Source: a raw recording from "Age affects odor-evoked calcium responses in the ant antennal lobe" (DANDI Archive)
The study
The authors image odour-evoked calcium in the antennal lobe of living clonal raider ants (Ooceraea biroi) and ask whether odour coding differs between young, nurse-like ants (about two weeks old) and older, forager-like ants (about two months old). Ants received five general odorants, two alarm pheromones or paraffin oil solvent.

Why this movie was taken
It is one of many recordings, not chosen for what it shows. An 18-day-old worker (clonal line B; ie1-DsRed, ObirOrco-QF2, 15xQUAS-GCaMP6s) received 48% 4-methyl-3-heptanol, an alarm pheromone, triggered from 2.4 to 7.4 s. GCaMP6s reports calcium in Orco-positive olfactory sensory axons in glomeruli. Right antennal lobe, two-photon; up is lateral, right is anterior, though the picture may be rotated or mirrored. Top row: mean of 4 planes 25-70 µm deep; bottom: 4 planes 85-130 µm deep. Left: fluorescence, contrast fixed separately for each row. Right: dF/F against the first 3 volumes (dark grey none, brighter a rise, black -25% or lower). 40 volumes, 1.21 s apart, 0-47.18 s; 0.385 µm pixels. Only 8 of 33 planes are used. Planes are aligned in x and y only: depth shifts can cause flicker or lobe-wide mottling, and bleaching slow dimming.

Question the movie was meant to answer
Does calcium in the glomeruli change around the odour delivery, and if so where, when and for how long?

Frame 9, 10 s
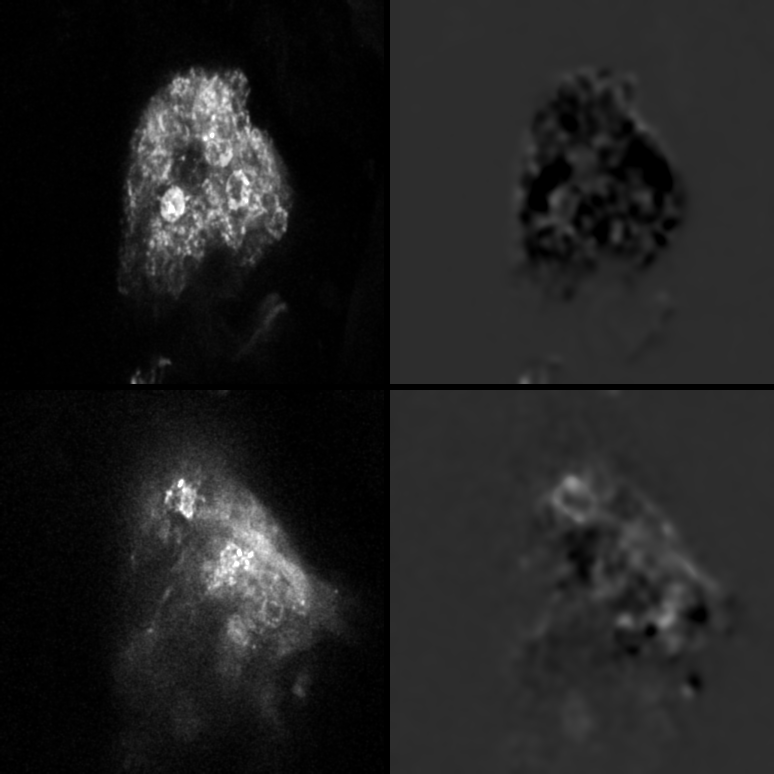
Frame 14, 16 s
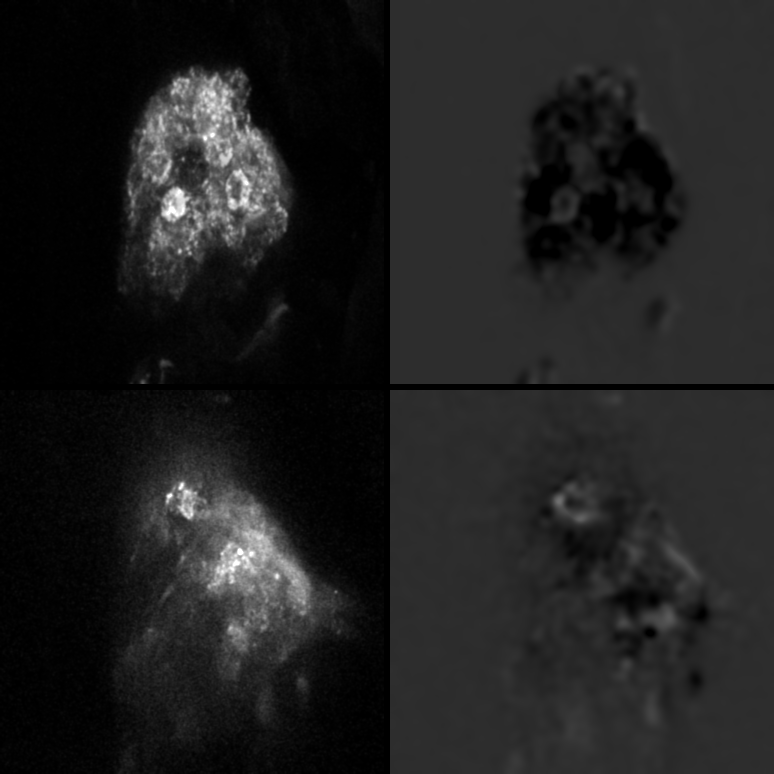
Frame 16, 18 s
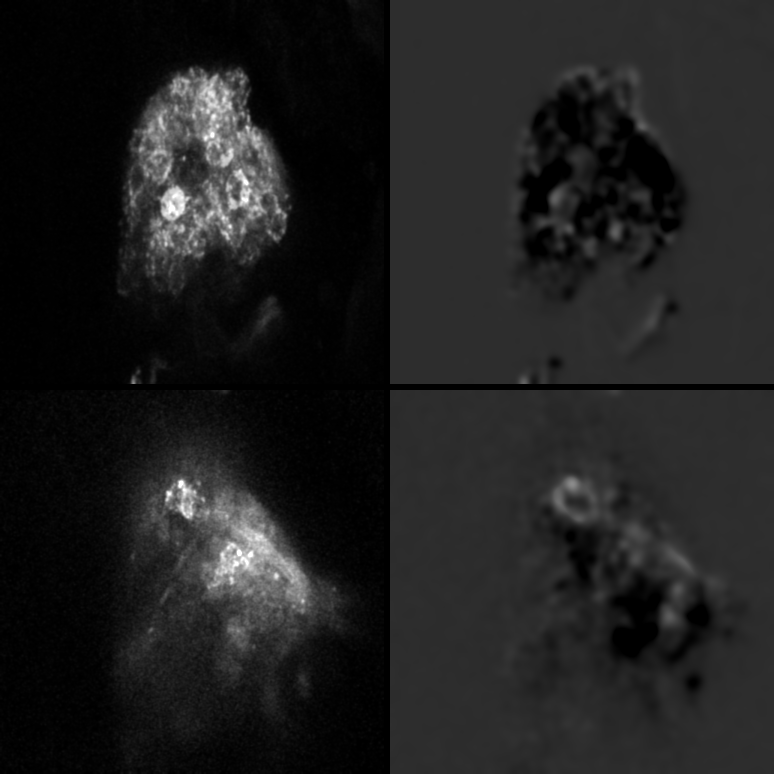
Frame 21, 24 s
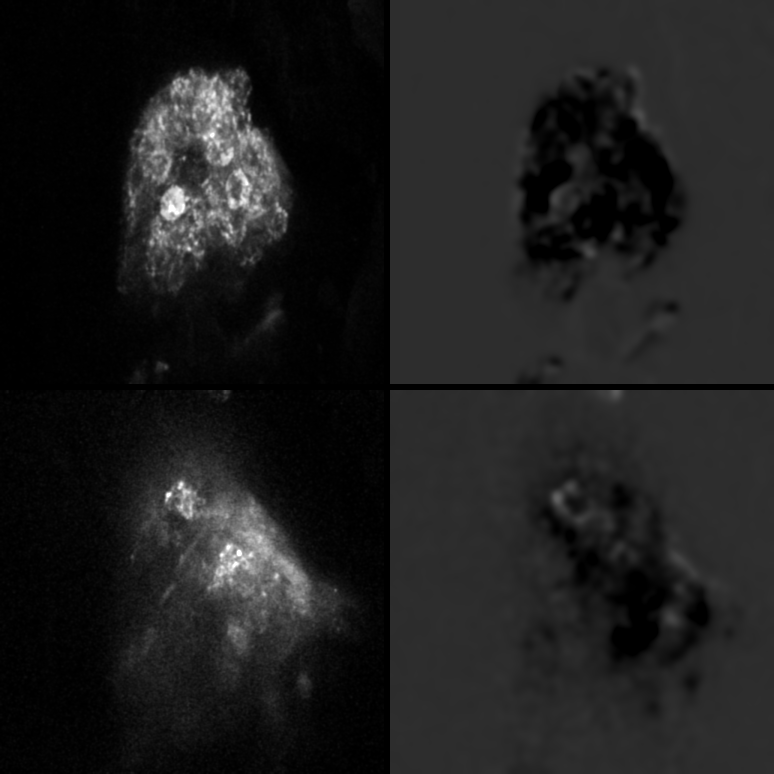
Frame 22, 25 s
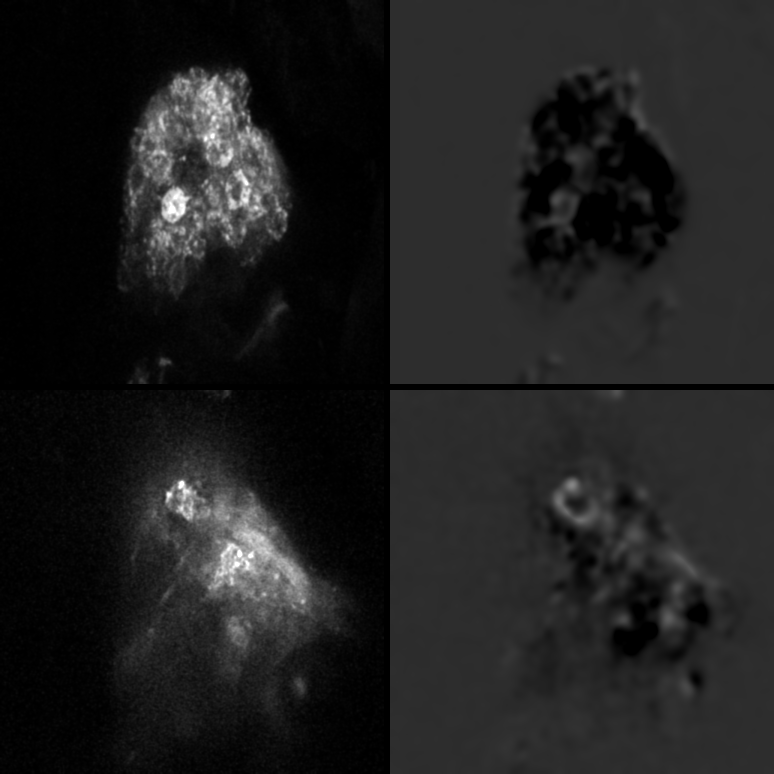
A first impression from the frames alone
One deep anteromedial glomerulus responds late and outlasts the pheromone pulse. Frames: the site stays near baseline through 8 s, brightens at 10 s and again at 15 s, then shrinks to almost nothing by about 31 s. When the brain takes a similar position, the rise grows and then falls: by the notes about 5% at 4 s, 43% at 10 s, 51% at 15 s, 34% at 23 s, 21% at 25 s and 2% at 45 s. Known: GCaMP6s lag and decay last seconds at most, so they do not easily explain a first rise about 7 s after trigger onset and a tail beyond 20 s. Inference: odour may arrive or clear slowly, receptors may keep firing, or transmitter release may be modulated. A sparse input channel for alarm pheromone is the most interesting reading. Position swings and drift leave amplitude and onset uncertain.

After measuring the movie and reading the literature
An ordinary sparse response to an alarm pheromone
In this ant one small deep spot in the smell centre really does brighten after the alarm pheromone is switched on, but its late start and slow fade resemble those of the clearest responses in four other recordings from young ants, one of them to a non-alarm odour, and its peak falls inside the time window the authors used.

Three tests the reading would need could not be run: no solvent trial was supplied, odour at the antenna was not measured, and only 8 of 33 planes are here, as two four-plane averages.

Within those limits, olfactory sensory axons at one small deep anteromedial site show a real, local calcium rise after 4-methyl-3-heptanol. Fluorescence stays at 177-204 counts for seven volumes, is 212 at 8.5 s, jumps to 345 at 9.7 s and 370 at 14.5 s, stays raised but unsteady to about 25 s and ends near 170. The first reader's numbers are essentially right.

The main worry is the brain shifting in depth. Predicting the site from image structure elsewhere leaves +61% in frames 9-14 (z about 11), with 1, 2, 3, 4 or 6 components. In a lobe-wide check, 0 of 1,582 points elsewhere change as much, with or without correction. Another trial of this ant and odour, 1 of 1, shows two adjacent bright spots in the same region. Ethylpyrazine leaves the site flat (raw -5%). The plane averages could still distort amplitude or merge neighbours, so "one glomerulus" may be two.

The interpretation does not survive comparison. Half-rise is 8.6 s here, against 8.3, 7.8 and 8.8 s in three other pheromone recordings and 8.3 s for ethylpyrazine, a general odorant, at another glomerulus of this ant. That is five young-ant recordings from three ants. Sites chosen without a timing window give 8.0-9.3 s as the strongest deep site in 4 of 5, and as second-ranked in the fifth. The old-ant recording does not fit: its later rise vanishes after position correction. Half-fall here is 16.9 or 24.2 s depending on correction; corrected values elsewhere are 20.6-27.8 s, but one raw value is 30.2 s. The first clear rise here comes one or two volumes later than in two other recordings, and some weaker or drifting sites have other timings. So the timing is typical of the clearest responses, not universal.

The Methods give a ready account of lateness: air redirection had a 3 s delay, frames 1-5 were baseline because responses were typically not yet detected, and the peak window was frames 9-14. This trial peaks in it. Delivery delay as cause is inferred. The tail could be slow clearance, receptor activity or indicator decay. Axonal calcium outlasting an odour is known in flies.

The nearest paper is the source itself, which reports sparse alarm responses and, by its captions, plots six such glomeruli. I could not view the figures or name this glomerulus. Little is new beyond this one trial: it is genuine, and ordinary.

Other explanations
1. Depth shift, or averaging of four planes 15 um apart, creating the rise (about 7%). For: later frames differ from baseline (correlation falls to about 0.75); flicker follows position. Against: survives regression; no other lobe point changes alike; frames of partly similar position lack it (f38 198 against f13 370, a check, best match only 0.47). Averaging can alter amplitude and merge neighbours, and this is not excluded.
2. A specially late or persistent pheromone channel (about 3%). For: tail outlasts the trigger by about 10 s or more; f9 start slightly later than two other recordings. Against: ethylpyrazine at another glomerulus of the same ant has a similar half-rise and half-fall.
3. Spontaneous activity or response to air switching (about 3%). For: no solvent trial available. Against: recurrence in 1 of 1 repeat trial; raw -5% with ethylpyrazine at the site; Methods say each ant was confirmed stable to paraffin oil.
4. Bleaching or display scaling: excluded for the rise, because local fluorescence nearly doubles (177-204 to 345-370) while the shallow lobe mean dims from 619 to about 510.

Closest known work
PMC11265976 (opened; nearest): same dataset, odour, age and indicator; sparse responses to 4-methyl-3-heptanol with windows matching this timing. Differs: averages trials and ants. Left as new: only the description of this one trial.
PMC5960692 (opened, passages): Drosophila receptor axons include "prolonged" responses outlasting odour, though in most glomeruli positive responses fell quickly and reached baseline within the 20 s recording. Differs: fly, general odorants, 10 s pulses with near-rectangular odour measured.
PMC9941220 (opened, keyword search): identifies this species' alarm pheromone; the search for glomeruli and calcium matched only references.
PMC13733831 (opened, very short text): no match to the words searched.
PMC10334690 (tried): not in the open collection.
PMC11449909 (not opened): stimulus duration coding in moth receptor neurons.

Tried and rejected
Frame matching by position gave only modest matches (best 0.23-0.52 by target frame), so I used regression. 
Position-corrected ethylpyrazine values at this site (-52%, z -9.7) are dominated by movement at frame 10; only the raw value (-5%) is used. 
Old-ant site (180,202): raw +31%, corrected -1%; its strongest window-free site keeps rising to 44.8 s; not counted. 
Measurements against uniform timing: the same ant's second spot has half-rise 7.3 s raw but 12.4 s corrected; ant 2's site has raw half-fall 30.2 s, 20.6 s corrected. Window-free picking also finds earlier or drifting sites: this ant's ring glomerulus at 5.9-6.6 s with no clear fall, a 5.0 s site in the same ant's other pheromone trial, shallow-row candidates at 3.2 s (ethylpyrazine) and 2.4 s (old ant), and many late drifts. I did not show these to be odour responses, so timing is a pattern among the clearest sites, not a rule. 
A larger script returned no output, rerun in reduced form.

